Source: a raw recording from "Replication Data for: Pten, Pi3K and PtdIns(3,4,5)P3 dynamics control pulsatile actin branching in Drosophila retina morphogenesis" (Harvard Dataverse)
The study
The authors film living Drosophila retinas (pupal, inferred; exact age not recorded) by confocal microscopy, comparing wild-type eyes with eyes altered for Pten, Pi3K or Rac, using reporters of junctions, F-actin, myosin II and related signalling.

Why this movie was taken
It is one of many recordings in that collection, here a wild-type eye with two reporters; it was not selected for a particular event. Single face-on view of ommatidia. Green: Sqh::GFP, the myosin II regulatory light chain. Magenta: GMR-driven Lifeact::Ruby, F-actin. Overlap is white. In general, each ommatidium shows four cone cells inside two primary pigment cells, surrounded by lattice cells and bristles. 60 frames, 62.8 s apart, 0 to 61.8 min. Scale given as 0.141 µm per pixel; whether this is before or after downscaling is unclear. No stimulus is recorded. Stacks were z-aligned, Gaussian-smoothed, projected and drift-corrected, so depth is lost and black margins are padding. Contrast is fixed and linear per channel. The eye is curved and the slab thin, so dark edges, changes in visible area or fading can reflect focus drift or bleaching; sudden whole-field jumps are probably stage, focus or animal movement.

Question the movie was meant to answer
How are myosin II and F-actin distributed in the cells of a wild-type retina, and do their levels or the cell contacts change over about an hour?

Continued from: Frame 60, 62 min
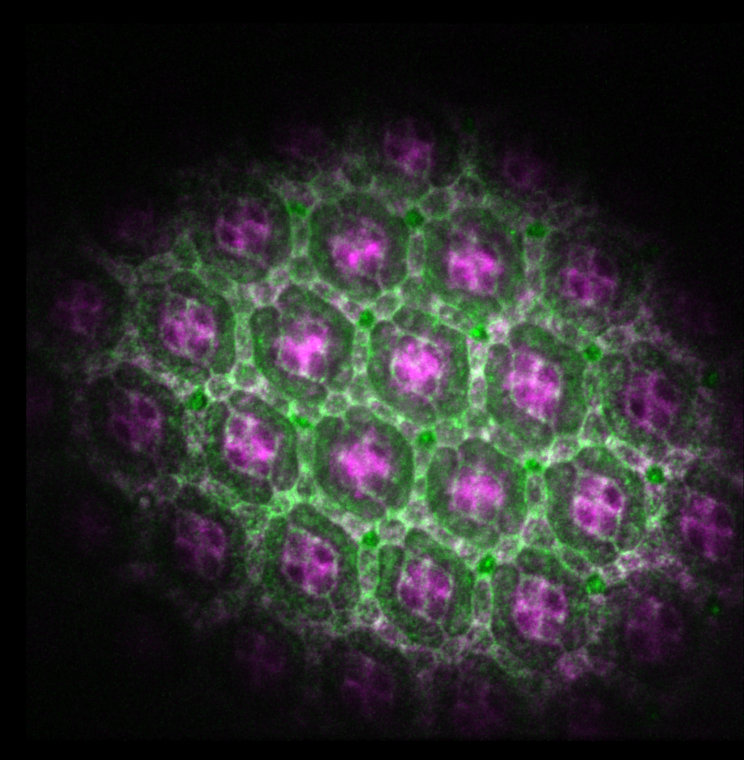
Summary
The wild-type retina keeps its ommatidial plan while its lattice cells rebuild their contractile cortex one at a time, and one lattice cell leaves the surface. Cone quartets, primary pigment cell pairs and bristles keep their places from 0 to 62 min. Beside an upper bristle, a small Lifeact-rich lattice cell gathers Sqh around 8–13 min, closes its apex, and is gone by about 25 min; the longer cell next to it then meets the bristle and still does at the end. Surplus lattice cells are pruned by apoptosis in other work [PMC1950886], the probable explanation here. Other cells pulse reversibly. The six-sided cell below the end-to-end pair right of the central ommatidium is wide near 31 min, narrow near 40, wide near 51 and narrow near 58, without changing partners. The corner cell above that pair is Lifeact-rich at about 2–7, 17–20, 38–40 and 54 min, at irregular spacing. Pulsing medial actomyosin and contacts that alternately contract and grow are known in this tissue [PMC12848579]; tension was not measured here. The jumps at 21 and 41 min reflect sampled depth, and the one at 30 min probably a change of imaging settings.

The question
The movie answers this partly. Distribution is clearest at 0 and 41 min: Lifeact is strongest over the cone clusters and also marks the lattice, while Sqh is grainy in primary cells, concentrated along their outer borders and lattice contacts, and compact in probable bristle cells. Driver strength and projection prevent Lifeact brightness from ranking actin amounts between cell types. Local levels do change, best shown at 8–20, 36–40 and 48–58 min, where nearby cells change in opposite directions. A tissue-wide trend cannot be judged because depth drift, the step at 30 min and possible bleaching intervene. Most contacts in the central lattice keep their partners, but their lengths vary as cells narrow and widen; one side lost a cell and gained a lattice–bristle contact.

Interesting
First, the cell that disappeared concentrated actin and myosin before its apex closed over about fifteen minutes. Myosin-driven apical constriction may remove surplus lattice cells. I am confident that the apex was lost, less so that the cell died. A caspase reporter with a membrane marker in full-depth stacks would test this.

Second, the six-sided cell narrowed by about 40% and recovered, then narrowed again, with Lifeact tending to be higher when it was small. What lets this cell re-expand while the other vanished is the useful comparison. Confidence is moderate for the size change, which continued between depth jumps, and low for its cause. Junction tracking with myosin in many cells, and Rac or Rho perturbation, would test whether protrusion restores the contacts.

Third, one cone cell toward the lower right darkened relative to its siblings before the depth changes at 21 and 41 min and again near 57 min, and brightened at both depth changes. This argues for focal drift or tilt over individual loss of apical actin, although partial recovery by 62 min came without a refocus. Full-depth stacks would settle it.

